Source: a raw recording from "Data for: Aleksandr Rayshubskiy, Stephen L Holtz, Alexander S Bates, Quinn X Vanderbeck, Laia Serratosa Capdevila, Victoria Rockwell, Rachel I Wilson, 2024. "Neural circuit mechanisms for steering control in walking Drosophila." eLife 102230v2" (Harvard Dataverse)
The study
The paper concerns neural circuits for steering in walking Drosophila. This deposit holds 177 two-photon trials from four experimental and four control flies. From file labels, it is inferred that E-PG compass neurons carry the calcium indicator GCaMP6f and that pump puffs (presumably ATP) were meant to activate P-EN1 neurons through the channel P2X2; controls lack the P-EN1 driver.

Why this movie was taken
It is one experimental trial of many, not chosen for its content. It shows the central complex of a living fly, inferred to be tethered on a ball. Top: green, inferred GCaMP6f; magenta, red detector of unknown source. Bottom: green dF/F of the same field, black-red-yellow-white for 0 to 1.8, with F each pixel's 20th percentile. There are 250 frames, 0.2421 s each, over 60.5 s. Inferred puffs: 13.2, 26.3, 35.9 and 51.6 s. Each frame averages 3 volumes of 16 planes, so depths overlap. Images are smoothed, without motion correction, so brain movement can alter dF/F. The neuropil is unnamed and may extend out of the field; scale and orientation are unknown. Walking is not shown.

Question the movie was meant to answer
Does the green signal change in strength or position during the trial, and does any change relate to the puff times?

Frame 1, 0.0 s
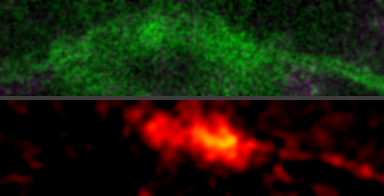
The E-PG neurons form the fly's compass. Each has dendrites in one wedge of the ring-like ellipsoid body and sends an axon to the protocerebral bridge. In other work, local excitation and broad inhibition through their circuit sustain one ellipsoid-body "bump" of activity whose position tracks heading, with matching peaks in the bridge. P-EN1 neurons combine heading with turning signals and return E-PG input to a shifted position, so the bump rotates as the fly turns [PMC5440168]. ATP, presumably puffed onto P-EN1 neurons carrying P2X2, should excite them and push the compass off its current heading; the first puff is inferred at 13.2 s, so this frame precedes stimulation.

The E-PG population is already active in a restricted sector. GCaMP6f outlines an arched neuropil around a dimmer centre, perhaps part of the ellipsoid body, though a bridge view is not excluded. Calcium is raised from near the arch's crown onto the shoulder nearer a thin lateral strand, strongest on this strand-side shoulder with a weaker second peak at the crown. The far shoulder contains indicator but sits near its own baseline, so expression alone does not explain the pattern. This is probably a heading bump, its two peaks perhaps reflecting overlapping depths. Weaker activity follows the strand, possibly neurites. One frame cannot show whether the bump is stationary or moving.

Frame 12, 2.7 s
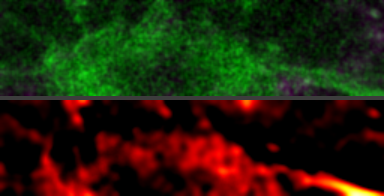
The E-PG population holds its activity between the crown and the strand-side shoulder for about the first 2.2 s, without a sustained rotation. The two peaks trade strength: the shoulder leads, then the crown, then both, and by 2.2 s the shoulder again. A heading bump held by recurrent excitation could waver like this while the fly makes small heading changes, but the swings are about as large as the frame-to-frame flicker, and walking is not shown. All of this precedes the first inferred puff in this trial, so no puff in the record explains it.

From 2.4 s the brain is displaced. The strand and the neuropil's outline sit lower together, and dF/F rises along the strand by 2.7 s while falling to zero just above it, as displaced tissue would produce. The strand's apparent surge is therefore weak evidence for calcium entry. The sector's dimming and the far shoulder's new signal could include real redistribution of E-PG activity, but this frame cannot separate that from movement.

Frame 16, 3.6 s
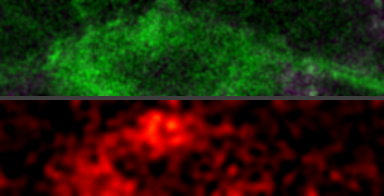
The E-PG population does not simply regain its first pattern as the brain returns toward its usual position; by 3.6 s it is active at the crown with a weaker patch low on the far shoulder, which was silent at the start. The strand's dF/F falls sharply by 2.9 s and is near baseline by 3.4 s, yet the strand remains plainly visible in GCaMP6f and sits slightly higher. Returning tissue explains this better than calcium clearing from neurites, supporting the earlier view that the strand's surge was displacement.

E-PG activity lies mainly at the crown and the strand-side shoulder through 3.2 s, becomes weak and spread over both shoulders at 3.4 s, then concentrates at the crown and the far shoulder at 3.6 s. Raw GCaMP6f also brightens in both places, so some calcium rise there is likely. A small heading change away from the strand-side sector could produce this sequence, but it begins while the brain is still recovering, so it is weak evidence for rotation. The first inferred puff is still almost 10 s away.

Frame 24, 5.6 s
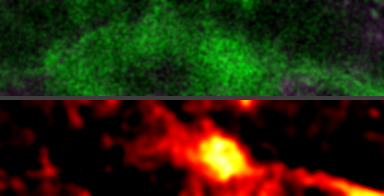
The E-PG population probably moves its bump from the crown back onto the strand-side shoulder, where it began, the clearest shift so far. Activity on the far shoulder fades by 4.6 s and stays low, while the crown recovers and strengthens through 5.3 s with a weak patch already on the strand-side shoulder. By 5.6 s that shoulder surges to near the top of the dF/F range as the crown falls back.

The brain moves again at 4.4 and 5.6 s, judging by the strand's dF/F flare and lower position. At 4.4 s, however, a similar displacement brought no such shoulder peak, and now raw GCaMP6f also brightens there. Real calcium entry is therefore likely, though movement may distort its size and outline.

A turn could cause this: P-EN input would excite neighbouring E-PGs while shared inhibition quiets the old sector. The weak early shoulder patch suggests handover rather than smooth sliding. The first inferred puff is over 7 s away, so the compass can shift this far without one.

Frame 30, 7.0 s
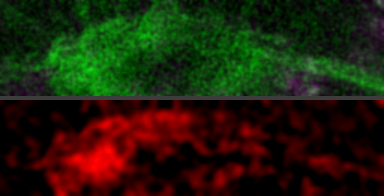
The E-PG bump probably reverses course, moving from the strand-side shoulder back through the crown and onto the far shoulder. Strand-side activity peaks at 5.8 s, then shares the arch with a new crown peak at 6.1-6.3 s. By 6.6 s the crown dominates, in raw GCaMP6f as well as dF/F. The strand stays displaced and bright throughout this transfer, so brain movement explains it poorly; this strengthens the case for real calcium redistribution. The overlapping peaks again suggest handover between E-PG groups, with neighbours recruited while fading activity and inhibition quiet the old sector. A turn opposite to the earlier one could drive this through P-ENs.

The collapse at 6.8 s is less trustworthy: the strand's dF/F falls at the same moment, so the brain is resettling, and the displaced position had probably inflated the earlier amplitudes. By 7.0 s a weaker bump occupies the far shoulder, outside the sector held at the start, and raw GCaMP6f brightens there too. The first inferred puff is still 6 s away, so this long sweep around the arch is spontaneous with respect to the puffs.

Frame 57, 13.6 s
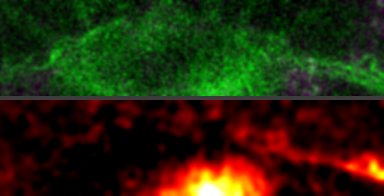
The E-PG bump settles on the far shoulder, fades and rebuilds there, then moves through the lower arc to the strand side as the inferred 13.2 s puff arrives. It is strong between 8.0 and 9.2 s, reaching toward the crown, then shrinks to weak activity on the lower shoulder by 10.9 s. It returns at 11.7-12.4 s to near the top of the dF/F range, with no puff. By 12.6 s it is about half as strong, and by 13.1 s it leans along the lower edge. At 13.4 s both sides of the lower arc are weakly active, and at 13.6 s the far shoulder is at baseline while E-PG calcium saturates dF/F below the dim centre, toward the strand side, brighter in raw GCaMP6f too. Activity there suggests a closed ring, favouring the ellipsoid body.

In other work, exciting P-ENs with ATP displaces the bump, because their input recruits E-PGs elsewhere and inhibition silences the old sector. That fits the timing and the strong new bump. However, the downward lean had begun before the puff, so a spontaneous turn may have contributed. The strand's outer end brightens with the new sector while neighbouring tissue outside the E-PG signal stays in place, so calcium in neurites or a depth shift explains it better than the earlier kind of displacement.

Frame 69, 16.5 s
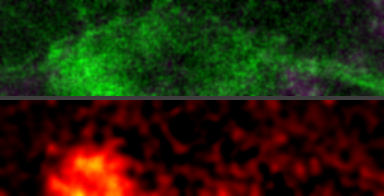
The E-PG bump holds its post-puff strand-side sector for about 1.4 s, then alternates between the two sides before returning to the far lower shoulder, near where it sat before the inferred puff. E-PG activity saturates dF/F and spreads along the lower arc at 13.8-14.0 s, narrows toward the strand side through 14.8 s, then weakens and leans up that side by 15.1 s. At 15.3 s both sides are active, the far shoulder slightly stronger; by 15.8 s the strand side has regained a strong bump, but by 16.5 s only the far shoulder is active, brighter in raw GCaMP6f too. This looks like two E-PG groups competing through shared inhibition until one wins, or a bump moving faster than the sampling can follow, rather than a smooth slide.

The strand's outer end dims each time strand-side activity falls, but neighbouring tissue stays in place throughout, so brain displacement does not explain the swaps. In other work, flies make compensatory turns when their heading signal is moved off its goal [PMC10881397]. The return about 3 s after the puff fits that, but walking is not shown, and fading stimulation or spontaneous turning could do the same.

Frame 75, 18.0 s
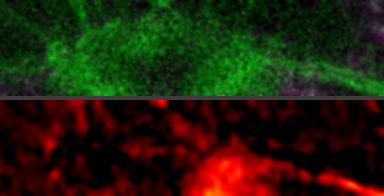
The E-PG bump regains the far lower shoulder only briefly, then gives way to activity on the lower strand side, near the post-puff sector. Calcium on the far shoulder peaks at 16.8 s and is still high at 17.0 s, but by 17.3 s both sides are only weakly active. The strand side then builds through 17.7 s and is alone by 18.0 s, with raw GCaMP6f brighter there too. No crown peak bridges the two, so this again looks like handover between competing E-PG groups, though a path below the field is possible.

The brain is displaced from 17.3 s, so the one-frame collapse is probably exaggerated. The swap itself is firmer: the new bump strengthens even as the strand's flare subsides.

This weakens the earlier idea of one group winning or a lasting return to a goal. Over 4 s after the puff, spontaneous turning is more likely than a direct ATP effect, but lingering P-EN1 excitation remains possible.

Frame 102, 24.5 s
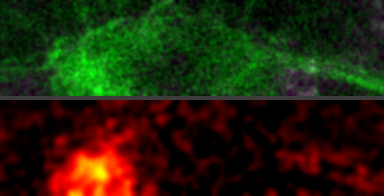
The E-PG bump revisits the strand side twice without a puff, then fades and rebuilds on the far lower shoulder. The strand-side activity of 18.0 s weakens by 18.5 s and a modest patch appears low on the far side at 18.7-19.0 s. At 19.2 s both sides are active; by 19.4 s only the lower strand side is, and it holds until 19.9 s. After a near-silent frame at 20.2 s the strand side surges, peaking at 20.7 s near the top of the dF/F range, brighter in raw GCaMP6f too, with the far shoulder at baseline. The brain stays in place through these visits, so they are probably real excursions of the compass, perhaps repeated turns or a slow aftermath of P-EN1 excitation.

Between about 21.3 and 22.8 s no sector clearly dominates: faint activity lies on the lower strand side, then at the crown and the far lower edge. By 23.3 s the far shoulder is active while the brain is briefly displaced, and at 24.5 s it is strong with the brain back in place, so displacement cannot explain the recovery.

In other work, E-PG bump amplitude rises with turning speed [PMC5440168]. The fly may have slowed and then resumed walking, although a bump partly below the field could also look weak. The second inferred puff is nearly 2 s away, so it did not trigger this recovery.

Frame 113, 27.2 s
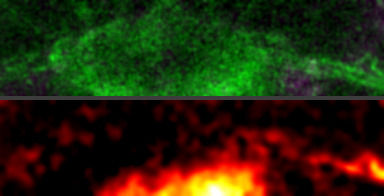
The E-PG bump leaves the far shoulder and travels along the lower arc to the strand side within about 1 s of the inferred 26.3 s puff, landing as it did after the first. Beforehand it strengthens through 25.5 s and leans toward the crown through 26.2 s. It is weaker at 26.5 s, and by 26.7 s that shoulder is nearly silent, in raw GCaMP6f too, with activity only along its lower edge. At 27.0 s the active patch lies farther along the lower arc, and by 27.2 s activity spans the arc and saturates dF/F near the post-puff sector of 13.6 s.

These successive frames show passage through the lower arc, opposite to the prior lean, as a fast sweep or overlapping handovers between neighbouring E-PGs; part of the path may lie below the field. A repeated landing place is expected if ATP excites the same P-EN1 cells each time, driving matching E-PGs while inhibition silences the old sector. This strengthens the puff link, but the unprompted visits at 18.0, 19.4 and 20.7 s reached a similar place. The strand's outer end brightens again while neighbouring tissue stays in place, so neurite calcium or a depth shift is likelier than displacement.

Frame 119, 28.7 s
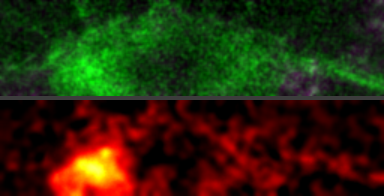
The E-PG bump slides up the strand-side shoulder, then switches abruptly back to the far lower shoulder about 2.4 s after the inferred puff. Activity along the lower arc first narrows into one saturated sector at 27.5-27.7 s, as expected if inhibition silences the flank nearer the far shoulder. It climbs by 28.2 s. Both shoulders are weakly active at 28.4 s, and by 28.7 s only the far one is strong, in raw GCaMP6f too. The brain stays in place through the switch, so displacement does not explain it.

The first puff gave a similar sequence: upward lean, two weak patches, then return. The repeat strengthens the puff link and fits fading P-EN1 drive or a corrective turn toward a goal heading, though walking is not shown. No crown peak bridges the switch. The paired patches, which earlier notes read as competition, could instead be a fast jump blurred by volume averaging and GCaMP6f's slow decay.

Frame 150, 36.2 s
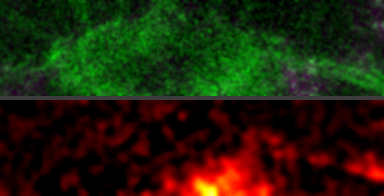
The E-PG bump stays mainly on the far side and the crown before the third inferred puff, then appears in the lower strand-side sector by 36.2 s, about 0.3 s after it. Activity is weak and spread to the crown at 29.9 s, perhaps as the fly slows, then surges on the far shoulder at 30.4 s, saturating dF/F; brain displacement at 30.4-30.6 s may inflate that peak, but the shoulder stays strong at 31.1 s with the brain back in place. E-PG calcium then stretches from far shoulder to crown from about 31.7 s, with the crown strongest at 33.3-33.8 s, probably a heading change of a wedge or two. Movement makes 32.3-32.6 s unreliable. By 34.6-35.5 s the bump is concentrated on the far shoulder again.

The far shoulder still holds a fading bump in the frame that spans the puff, with the strand side quiet; one frame later it is at baseline and raw GCaMP6f brightens strand-side. A third similar landing, this time almost immediate, strengthens the case for the same P-EN1 cells recruiting matching E-PGs while inhibition silences the old sector. The crossing falls between frames, so its route is not seen. The strand's outer end brightens again with no displacement.

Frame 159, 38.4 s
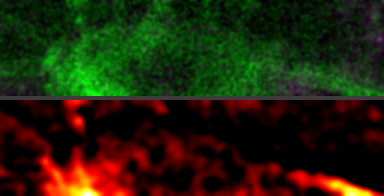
The E-PG bump holds its lower strand-side sector, then returns to the far lower shoulder about 2 s after the inferred third puff, as it did roughly 2.4 s and 3 s after the earlier ones. It saturates dF/F at 36.4 s, spreads along the lower arc toward the far side at 36.9 s, and re-concentrates slightly farther up the strand side by 37.4 s, at its strongest, perhaps as inhibition silences the flank again. It is weaker at 37.7 s, and by 37.9 s only the far shoulder is strongly active, with raw GCaMP6f brighter there.

The strand is near baseline at 37.9 s and the brain is in place, so displacement cannot explain the switch. The brain does move at 38.4 s, making that frame's amplitude unreliable. A change of depth could still affect the apparent spread along the arc.

This third return strengthens the puff link. Fading P-EN1 drive or a corrective turn would fit, and walking is not shown. The lower-arc activity suggests a route avoiding the crown, but the final crossing is unseen.

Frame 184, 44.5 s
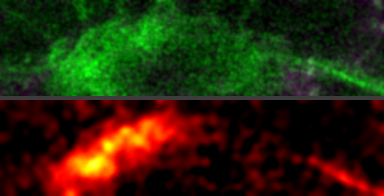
The E-PG population keeps its bump on the far shoulder for about 6 s after the third return, through a dip in strength, then extends it toward the crown. Activity reaches partway to the crown at 39.4 s, contracts by 40.3 s, weakens from 41.3 s to its lowest at about 41.5-41.8 s with only a faint trace on the other side, and rebuilds in place through 43.5 s. Recurrent excitation could preserve the heading while overall drive falls, perhaps as the fly slows; in other work the bump keeps its position when a fly is not moving [PMC12321575]. The brain is in place at 41.3-41.8 s, so the dip is probably real, but it jumps at 42.0 s and again at 43.5 s, which distorts those frames.

By 44.5 s E-PG calcium spans the lower shoulder to the crown, and raw GCaMP6f brightens at the crown. The strand is weaker than at 43.5 s, so displacement poorly explains this spread. A small turn probably recruited neighbouring E-PGs before the earlier ones quieted or their GCaMP6f signal decayed, as at 33.8 s. With the next inferred puff 7 s away, this is spontaneous, and the strand-side sector never takes over.

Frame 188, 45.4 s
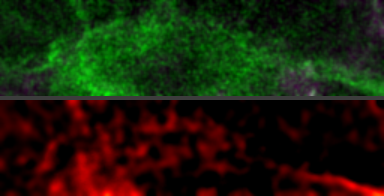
The E-PG bump withdraws from the crown and moves down the far shoulder to the lower arc, fading in view as it goes. Crown activity falls to a weak remnant by 44.7 s while the lower shoulder strengthens. The active patch then sinks and weakens through 45.2 s, and by 45.4 s only modest activity remains along the lowest visible edge, where raw GCaMP6f is also brightest.

A turn opposite to the one that carried activity toward the crown could drive this through P-ENs, perhaps taking the bump into wedges below the field, so the fading need not mean the compass is losing activity. A real drop in drive, as when a fly slows, would look similar. The strand brightens at 45.4 s, but neighbouring tissue stays in place, so the last drop is not a displacement artefact; a small change of depth remains possible. No puff is inferred for another 6 s, so this movement is spontaneous.

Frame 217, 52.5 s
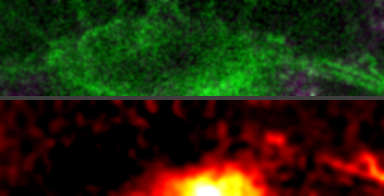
The E-PG bump brightens and fades repeatedly on the far lower shoulder, then appears in the lower strand-side arc within about 0.4 s of the inferred 51.6 s puff, the fourth such landing. The shoulder recovers strongly at 46.2-46.4 s and falls back by 46.7 s; from 47.0 to 48.4 s only weak activity remains, mostly along the far side's lower edge. It is strong again at 49.1 s, dips at 49.3 s, and nearly saturates dF/F at 50.1 s while the strand is near baseline, so displacement cannot explain the recoveries. Rising and falling drive in place would fit, and so would a bump that dips in and out of the field's lower edge.

At 51.3 s the far shoulder's bump is weaker and lower, but it regains strength in the next two frames, the second of which contains the puff. By 52.0 s the far shoulder is nearly silent and the lower strand side is active; by 52.5 s that sector saturates dF/F and raw GCaMP6f brightens across the arc. A strong, steady bump lost within one or two frames of the puff is hard to explain as prior drift and fits abrupt P-EN1 drive with inhibition of the old sector. The strand's outer end brightens again while the brain stays in place.

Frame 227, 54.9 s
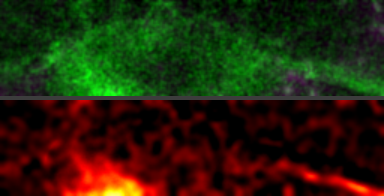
The E-PG bump holds the strand-side sector, shifts up it, then returns to the far lower shoulder about 3 s after the inferred fourth puff, within the 2-3 s range of the earlier returns. E-PG calcium lies along the lower arc through 53.0 s, rounds into one patch higher on the strand side by 53.7 s, and peaks at 54.2 s with the far shoulder silent, as inhibition would produce. By 54.4 s the bump is weaker and a faint patch appears on the far shoulder; at 54.7 s both sides are active, and by 54.9 s only the far lower shoulder is strong, in raw GCaMP6f too.

The brain shows no displacement like the earlier ones through this sequence, so the maximum at 54.2 s is probably real, the largest of the trial. A bump strongest just before leaving weakens the idea that slowly fading P-EN1 drive alone ends the displacement. A fast corrective turn fits better, since E-PG activity rises with turning in other work [PMC5440168], but walking is not shown. The crown stays quiet, so the crossing is either a handover or a passage along and below the lower edge of the field.

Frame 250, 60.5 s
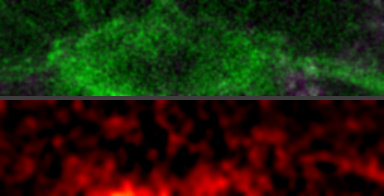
The E-PG bump climbs the far shoulder after its return, then crosses to the lower strand-side arc without a new puff, and ends weak and split. E-PG calcium centres higher on that shoulder at 55.9 s, reaches the crown by 56.4-56.9 s, draws back to a strong patch on the shoulder at 57.3 s, and dims by 57.8 s. The strand is near baseline at 56.9 s, so displacement poorly explains the climb; a small turn and return could. By 58.3 s the far shoulder is nearly silent and moderate activity lies strand-side, holding about 1 s and weaker at 59.5 s. At 60.5 s faint strand-side activity accompanies a stronger patch on the far shoulder's lower edge, also bright in raw GCaMP6f, probably another handover at low drive, perhaps as the fly slows.

The strand's outer end brightens during this visit too, though no puff is near and the brain stays in place, which fits calcium in neurites of the active E-PGs better than a mechanical effect of the puff.

This visit, nearly 7 s after the last inferred puff, shows that spontaneous heading changes also reach this sector, so landing place alone is weak evidence for ATP. The puff link rests on four similarly timed, stronger jumps and returns; controls and walking records are needed to test it.

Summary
E-PG neurons hold the fly's heading as a bump of activity, kept in place by local excitation and broad inhibition. P-EN1 neurons shift it during turns [PMC5440168]. GCaMP6f shows E-PG calcium here around a dim-centred arch, probably part of the ellipsoid body.

The bump began on the crown and strand-side shoulder, revisited that shoulder at 5.6 s, then swept over the crown to the far shoulder by 7.0 s, where it mostly stayed. After each inferred puff it appeared in the lower strand-side arc (13.6, 27.2, 36.2 and 52.0 s) and returned 2-3 s later (16.5, 28.7, 37.9 and 54.9 s). At 26.7-27.2 s its passage along the lower arc is visible. Between puffs it visited the strand side (18.0, 19.4, 20.7 and 58.3 s), weakened and recovered (21.3-24.5, 41.3-43.5 s), and stretched toward the crown (33.8, 44.5 and 56.9 s). It ended weak and split.

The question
E-PG activity clearly changes in both strength and position, and its position is very probably related to the puffs. All four inferred puffs were followed within about 1 s by loss of the far-shoulder bump and strong strand-side activity, in raw GCaMP6f too and with the brain in place. Sliding the four puff times together through the trial reproduces all four jumps in only about 1% of positions. The four post-puff bumps were also stronger than the later unprompted visits. Two other puff trials of this fly show the same strand-side rise after nearly every puff, and two control trials show none, though their signals are weak and partly out of field.

Causation through P-EN1 is still inferred. Unprompted visits to the same side occurred, and downward drift preceded the first puff. The cropped lower arc and missing walking records limit the test. Strength alone is a poor indicator, because it also rises and falls between puffs.

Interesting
1. The bump returned 2-3 s after every puff, at 54.9 s just after its peak. This could be a corrective turn toward a goal heading, or the end of P-EN1 drive. I am fairly sure of the timing, not the cause. Walking records, varied puff lengths and P-EN1 imaging would separate these.

2. E-PG activity faded and rebuilt on the same shoulder, notably at 10.9-11.9 and 41.3-43.5 s. Heading memory may survive low drive, perhaps when the fly slows. Confidence is moderate, since a bump below the field could look weak. Full-ring, motion-corrected imaging with ball tracking would test it.

3. The strand's outer end brightened whenever the lower arc was active, after puffs and also at 20.7 and 58.6 s, when the brain was not displaced (correlation 0.93 in undisplaced frames, 0.72 away from puffs). This is probably calcium in neurites of the same E-PGs. It differs from the brief flares at 2.7, 17.3 and 38.4 s, when the whole brain shifted. Confidence is moderate, because a depth change is not excluded. A structural red marker and tracing the strand to its target would test it.

